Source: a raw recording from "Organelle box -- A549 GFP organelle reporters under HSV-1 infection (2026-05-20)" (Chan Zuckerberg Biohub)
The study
Live A549 human lung adenocarcinoma cells, each well carrying one GFP-tagged organelle marker, were left uninfected or infected with mCherry-tagged herpes simplex virus 1 at MOI 3 and filmed every 3 h on a spinning-disk confocal.

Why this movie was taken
It is one field of the uninfected control for the EEA1 marker (9 control fields in well D4, 14 infected fields in well C4). Four panels show the same field. Top left: GFP-tagged EEA1, a marker for early endosomes, as a maximum projection that may not span the cells' whole depth. Top right: label-free phase reconstructed from brightfield, one plane. Bottom left: the virus's mCherry channel, one plane; no virus was added to this well. Bottom right: Hoechst (DNA), one plane. There are 7 frames, at 0, 3, 6, 9, 12, 15 and 18 h after virus was added to the infected wells; later frames had no cells in focus and were cut. Scale 0.349 µm per pixel. Contrast is fixed, fluorescence is shown with gamma 0.7, and the brightest parts can saturate. Bleaching, drift and focus are not corrected. Cells can move, divide or detach unseen between frames. Fields of one well may overlap and are not independent replicates.

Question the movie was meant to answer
Without virus, how do the EEA1 signal, the cells and their nuclei look over 18 h, and what, if anything, changes, as a baseline for the infected wells?

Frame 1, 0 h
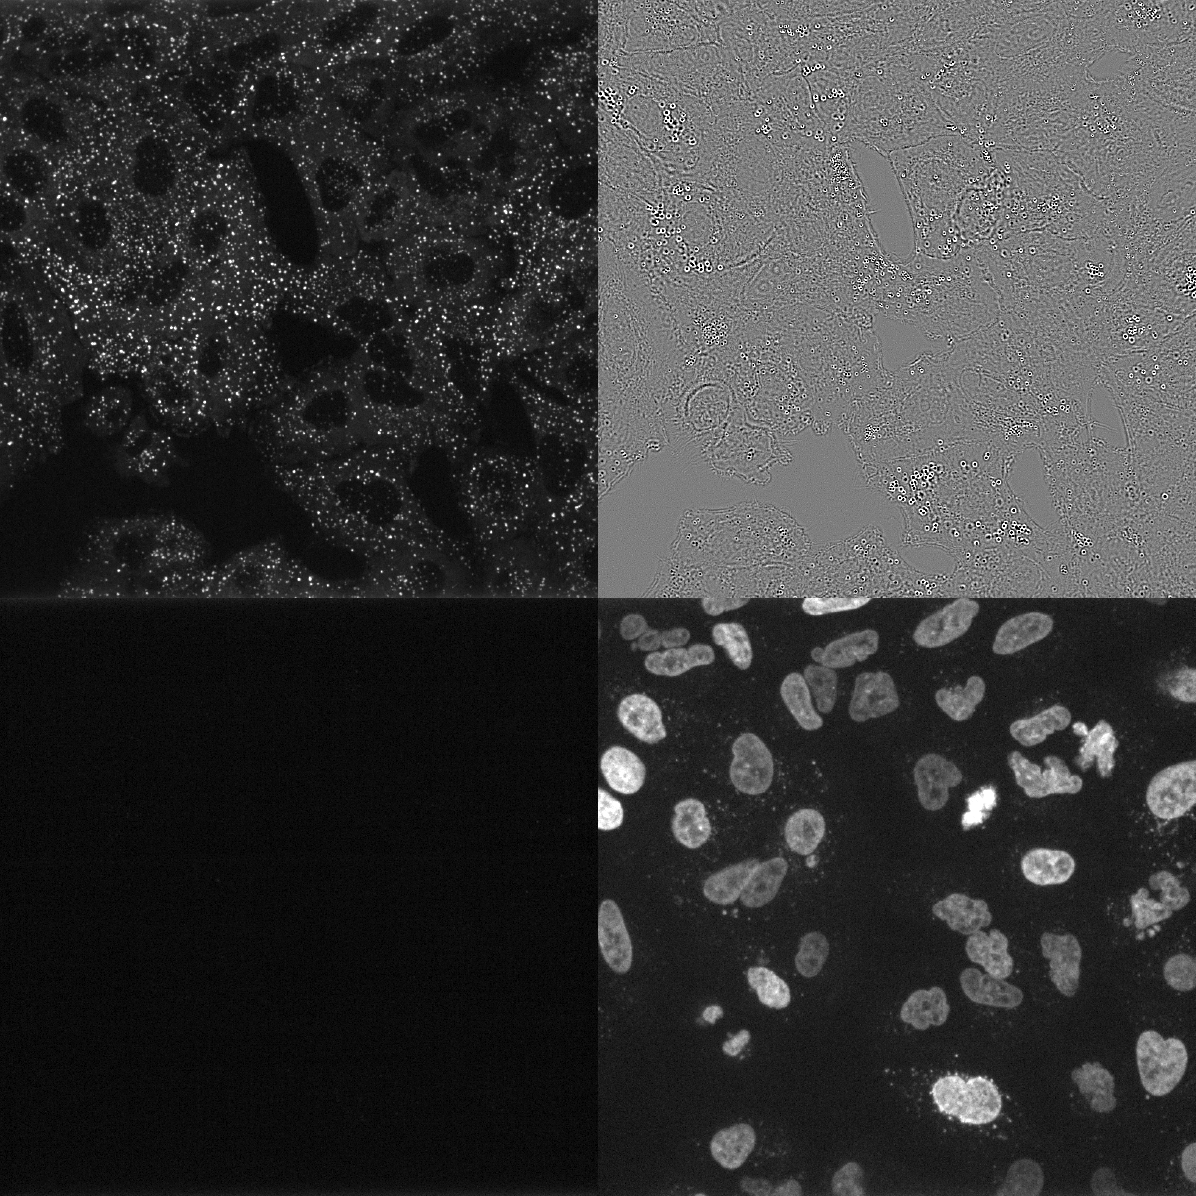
EEA1 marks early endosomes, the first sorting stations for material taken in at the plasma membrane. It is known to bind active Rab5 and the lipid PI3P there and to tether membranes for fusion. HSV-1 can enter by endocytosis or by direct fusion, depending on cell type, and later remodels host membranes, so this well asks how the endosomes behave when no virus is present.

At 0 h the A549 cells form a nearly confluent sheet with a few cell-free gaps. Each carries many separate EEA1 puncta throughout the cytoplasm, over a dim haze that is probably unbound cytosolic EEA1; nuclei stand out as dark holes. Puncta are denser and brighter in some neighbours than others, reflecting differing reporter expression, endosome load or cell thickness. Refractile droplets in the phase image, probably lipid, do not by themselves indicate damage.

Most nuclei are in interphase, but several are lobed or accompanied by small DNA bodies, probably micronuclei, so irregular nuclei belong to this baseline. One rounded cell holds compact, bright chromatin, probably a metaphase plate. Beside the large gap, two adjoining rounded cells each contain a small condensed mass, perhaps daughters finishing division, though dying cells are possible. The mCherry channel is empty, as expected without virus.

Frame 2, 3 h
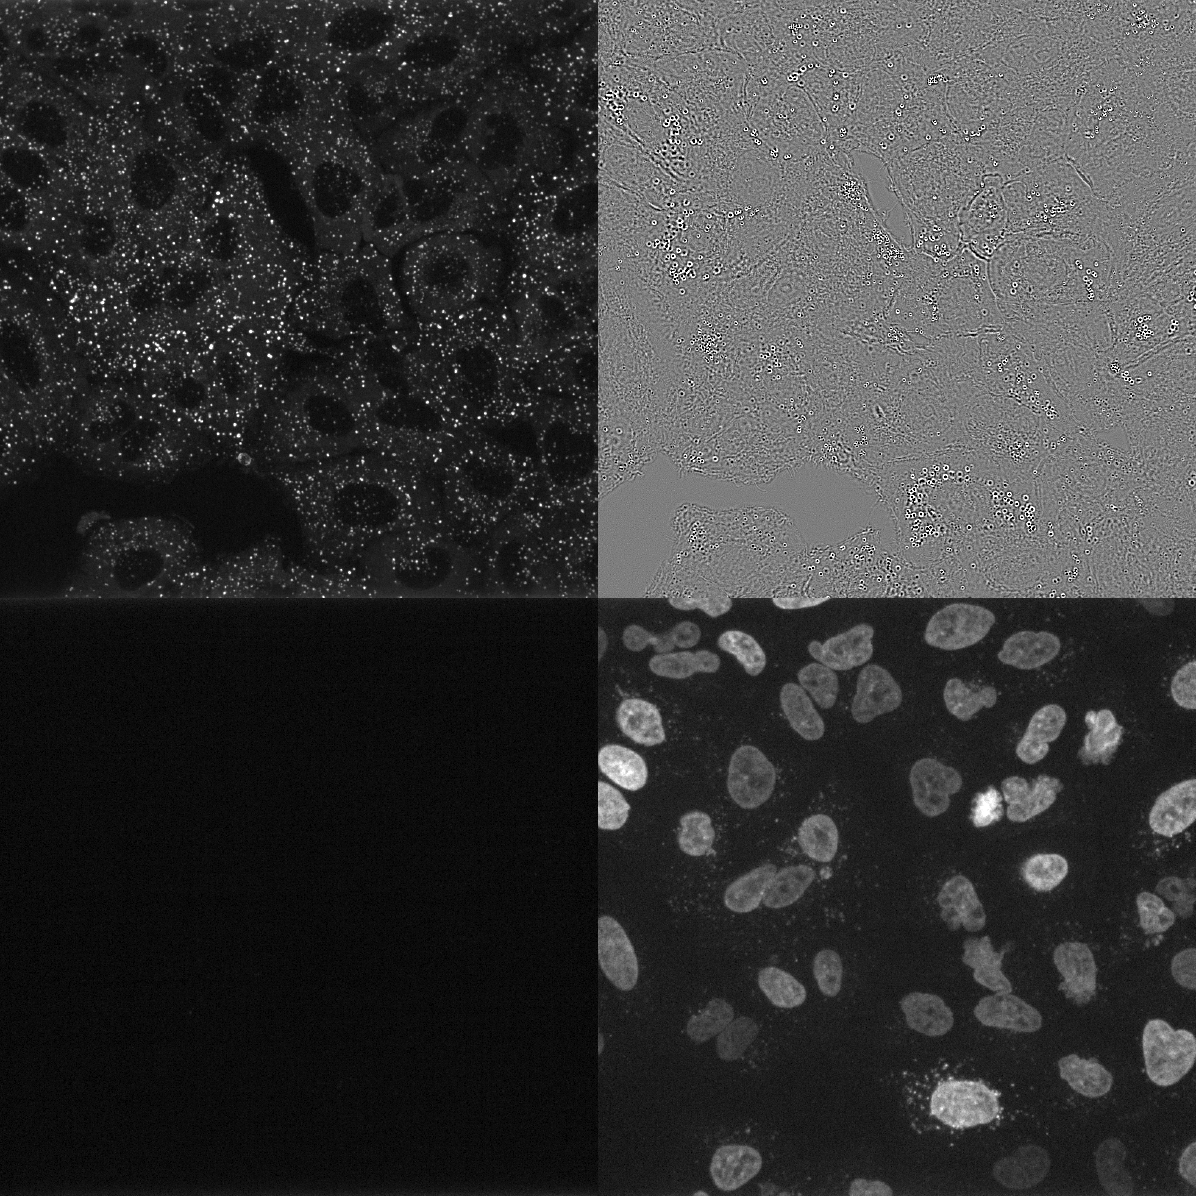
The sheet is still growing and spreading. Beside the large gap, the two small condensed masses have been replaced by two larger, dimmer, adjoining nuclei, and the rounded cells there have flattened. This supports the earlier reading of daughters finishing division: their chromatin decondensed as they re-entered interphase. Neighbouring cells have extended into the free spaces, closing or narrowing several, probably by lamellipodial spreading.

The supposed metaphase plate now looks doubtful: the chromatin is still compact and bright after 3 h and its cell is still rounded, with no daughters in view. Mitosis usually lasts about an hour, so arrest or death with condensed chromatin is more likely. Just below it, another cell has pulled in, with a dark rim between its EEA1 signal and its neighbours and a smaller, rounder nucleus, perhaps rounding for mitosis.

EEA1 remains in scattered puncta without overall clustering or loss, so the early endosome pool looks stable. Faint Hoechst specks around nuclei are more evident, perhaps dye held in vesicles. mCherry stays empty.

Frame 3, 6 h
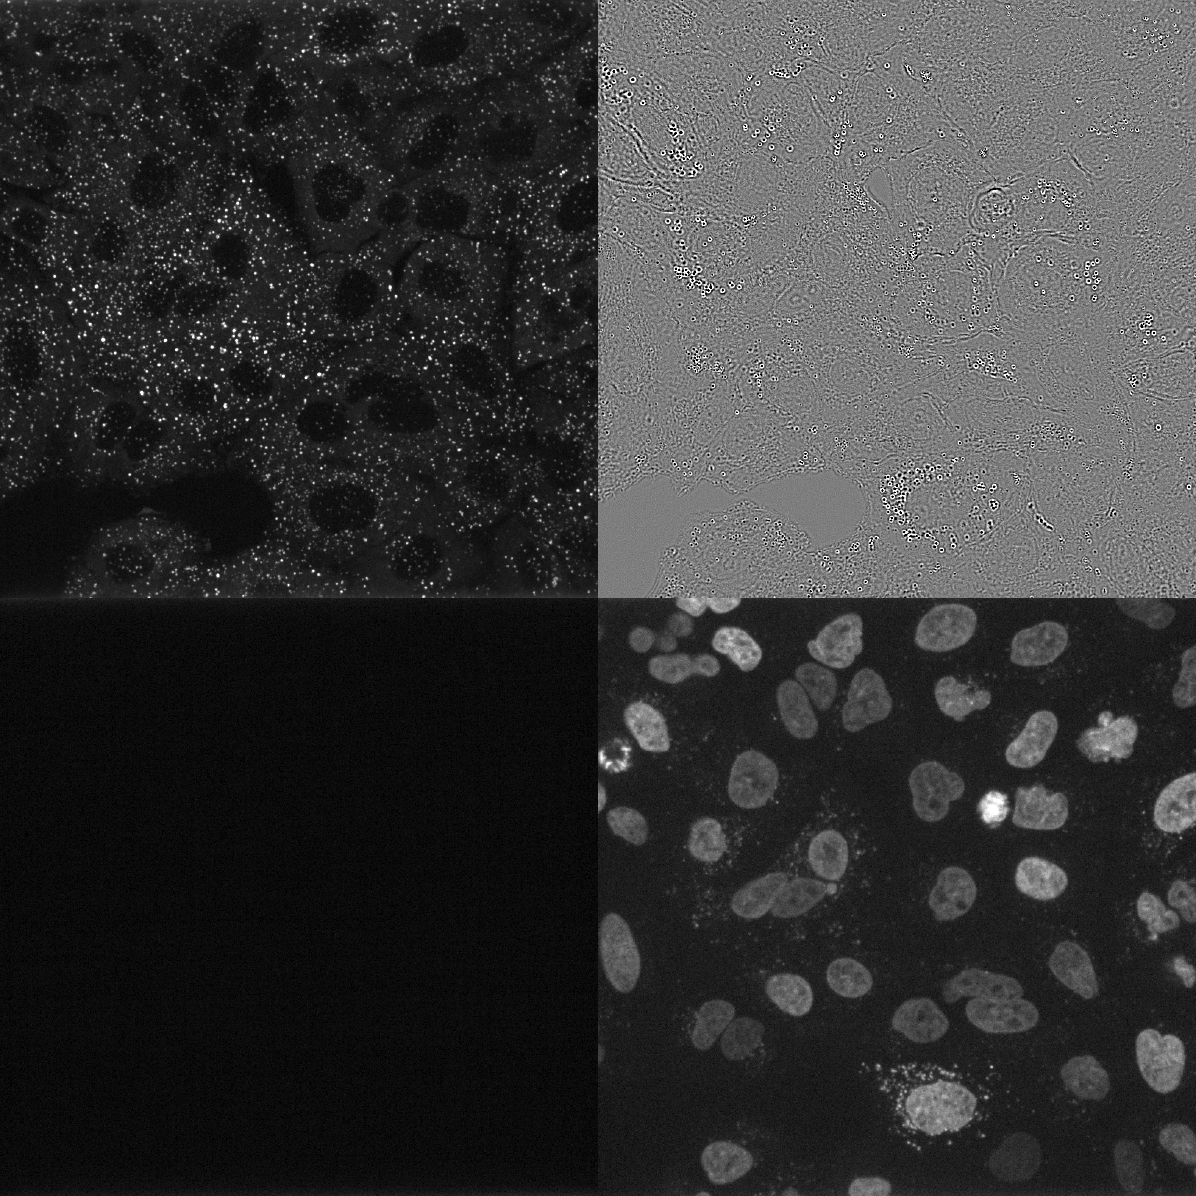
The uninfected sheet keeps proliferating and spreading. At its left edge, where two bright interphase nuclei sat at 3 h, one cell now shows condensed DNA in a ring with a dark centre, probably a prometaphase or end-on metaphase chromosome ring, though dying chromatin can look similar. The cell below the large gap has met the sheet above, splitting that gap in two, and the slit farther up has shrunk, so spreading continues.

The rounded cell with condensed chromatin is now smaller and rounder in phase and has not divided after 6 h, which favours death over prolonged arrest. Its neighbour has largely refilled its dark rim and keeps one broader nucleus, so my suggestion of mitotic rounding was probably wrong; it seems to have retracted briefly.

EEA1 puncta remain scattered, so there is still no sign of endosome clustering or collapse. Hoechst specks are more obvious around several nuclei, especially in the droplet-rich cell, probably dye accumulating in lysosomes or other vesicles. mCherry stays empty.

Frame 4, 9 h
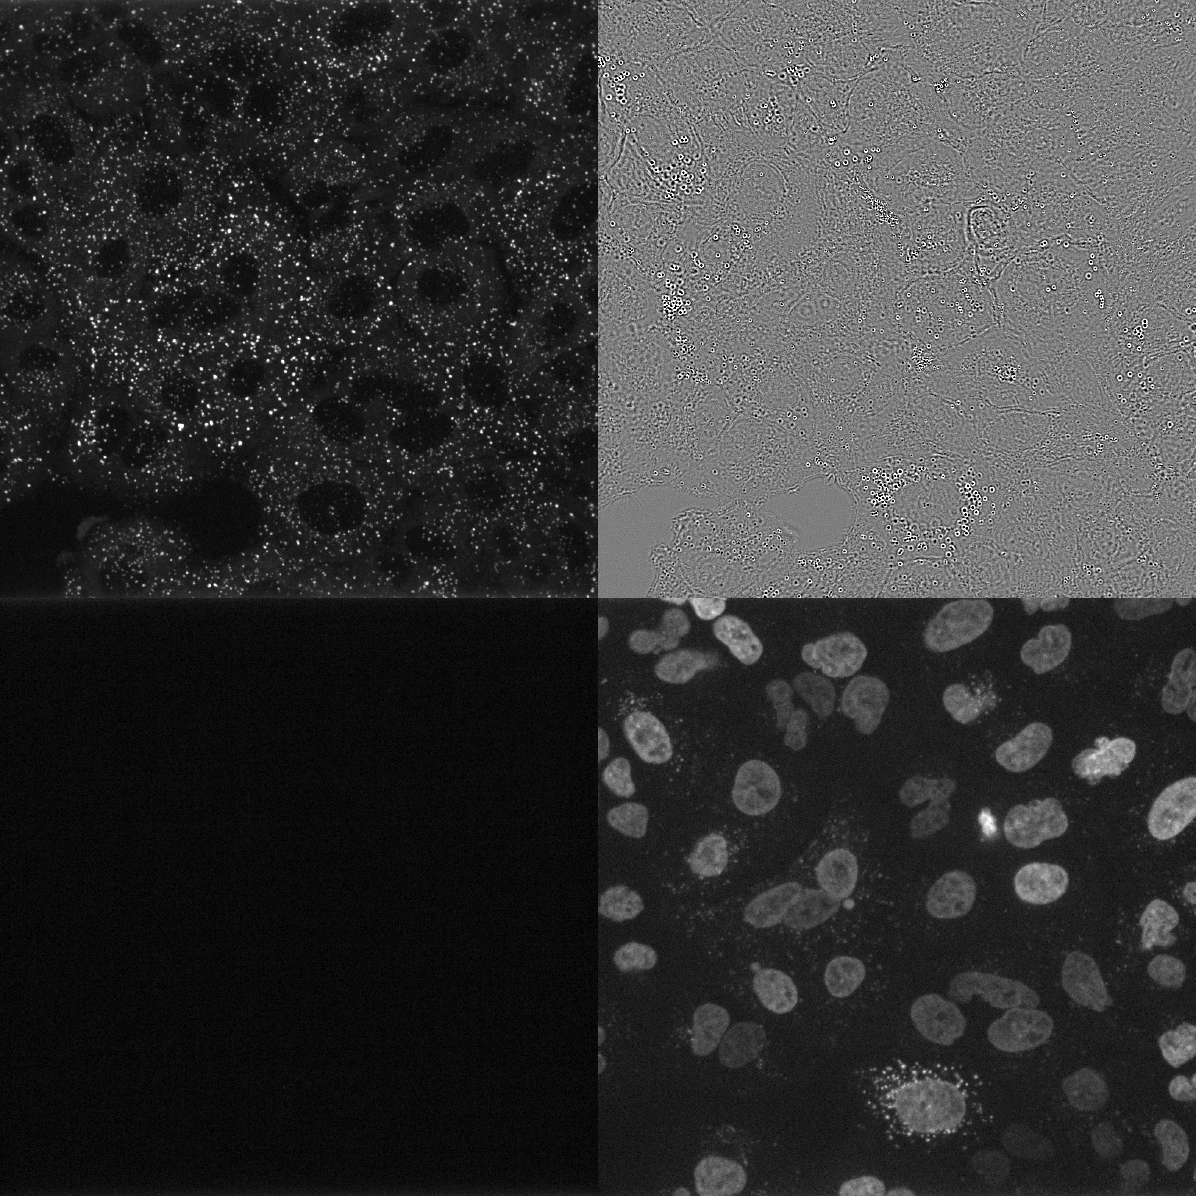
Cell division now dominates: in several places a single interphase nucleus at 6 h has been replaced by two smaller ones. The clearest case is the long nucleus near the left edge, and its EEA1-free nuclear hole has also become two. The lobed nucleus left of the condensed chromatin has given way to two small, dim, irregular nuclei, probably daughters, although nuclear fragmentation is possible. Fine EEA1 puncta crowd on the far side of each, most densely below, as endosomes might if two daughters had just drawn apart. Mitosis fits easily within the unseen 3 h. The DNA ring is gone and interphase nuclei lie there, supporting my mitotic reading, though its daughters cannot be traced with certainty.

The suspected dying cell's chromatin has shrunk to a narrow body about half its 6 h area without forming daughters, further favouring pyknotic death. The slit beside the small dim pair has closed and both halves of the lower gap have shrunk by about a quarter, so the sheet still fills free space despite isolated death.

Elsewhere EEA1 stays in scattered puncta, brightest in much the same central cells, suggesting that the early endosome pool persists through division. Hoechst specks now gather beside another nucleus, probably in vesicles. mCherry remains empty.

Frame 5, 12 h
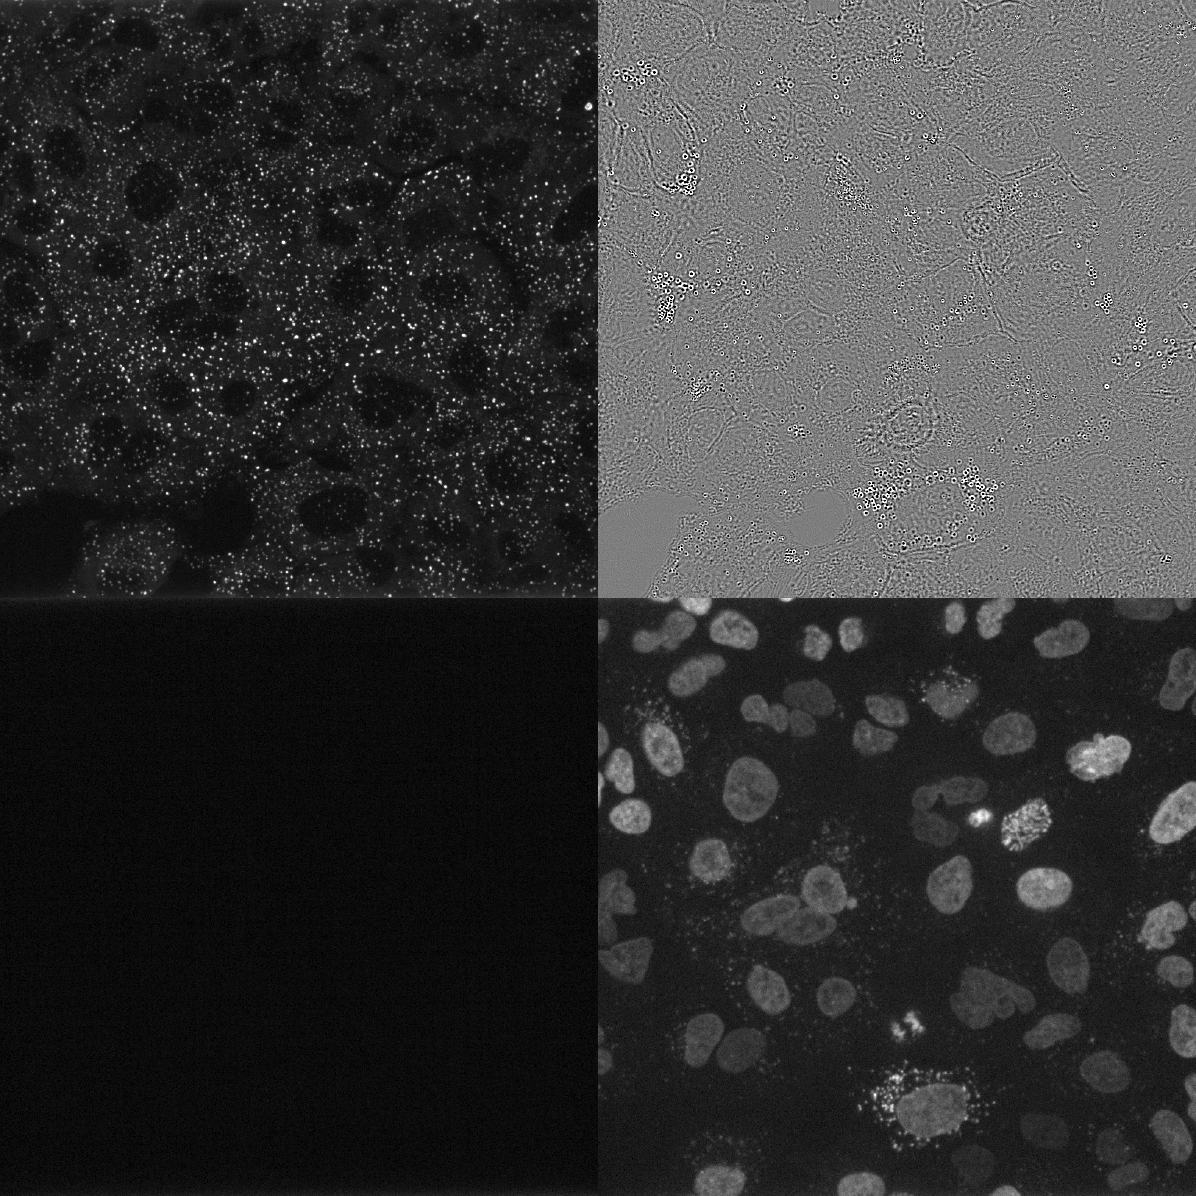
The uninfected sheet is still cycling, and this frame catches two cells at different points in mitosis. Just right of the dying cell's pyknotic body, a smooth interphase nucleus has resolved into bright threads within a nucleus-shaped outline, as expected when chromosomes condense in prophase. Above the droplet-rich cell, a nucleus has been replaced by irregular condensed clumps inside a rounded cell, probably prometaphase, though apoptotic fragments are possible. Near the top, three single nuclei have each given way to a pair of smaller ones, most likely daughters from divisions in the unseen interval.

The pyknotic body stays compact and undivided. The dim nucleus beside it still shows adjoining lobes, so my reading of daughters at 9 h is less secure; one multilobed nucleus fits equally well.

The smaller remaining gap has narrowed. EEA1 puncta stay scattered without lasting clustering, so ongoing division does not visibly reorganise early endosomes across the sheet. mCherry remains empty.

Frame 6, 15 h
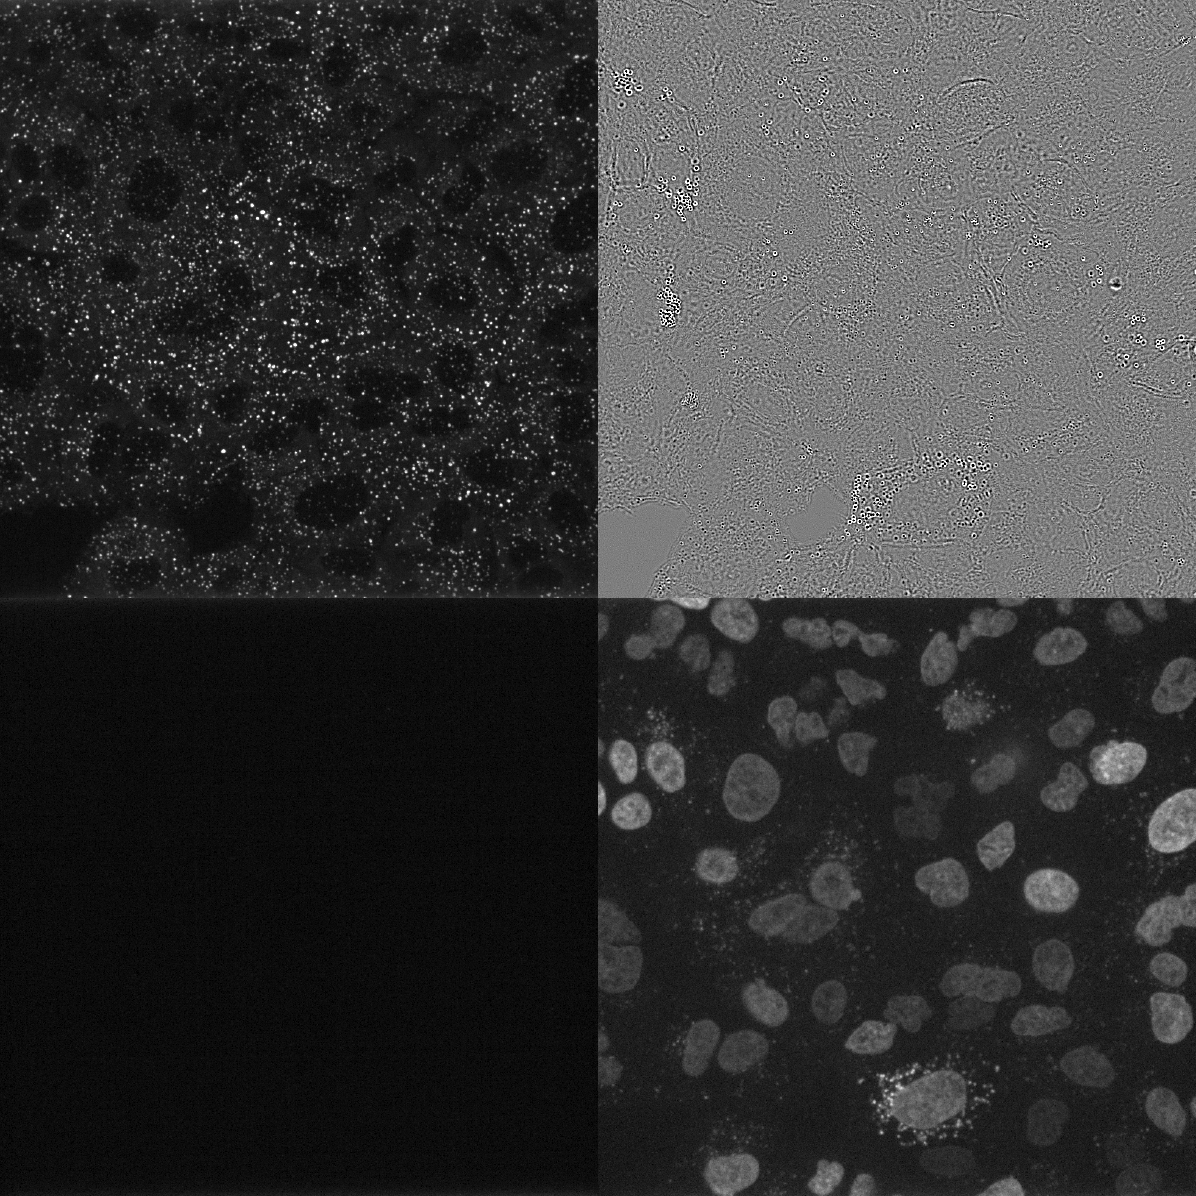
Both mitoses caught at 12 h appear to have finished. Above the droplet-rich cell, the condensed clumps have become two adjoining interphase nuclei and the rounded cell has flattened, so prometaphase fits and the apoptosis I allowed for is unlikely. The prophase nucleus has also gone. Four modest nuclei now lie where it and one neighbour lay, so both cells probably divided, although crossing between frames hides which daughters pair. Higher up, the pair present at 12 h has moved apart, as daughters do when they spread and migrate.

The pyknotic body has disappeared, and so has the droplet-laden, rounded cell around it in phase. Its neighbours' EEA1 puncta cover the site and the dark rims have closed, leaving no hole. About 28 µm away a faint, out-of-focus DNA glow has appeared, perhaps the dead cell lying above the sheet. Extrusion is the likeliest route; engulfment or loss from the plane is possible. The dim multilobed nucleus nearby remains lobed, favouring one abnormal nucleus or a binucleate cell left by incomplete division.

EEA1 puncta stay scattered. The smaller lower gap shrinks by roughly a fifth and the larger by about a tenth, so spreading continues slowly. mCherry remains empty.

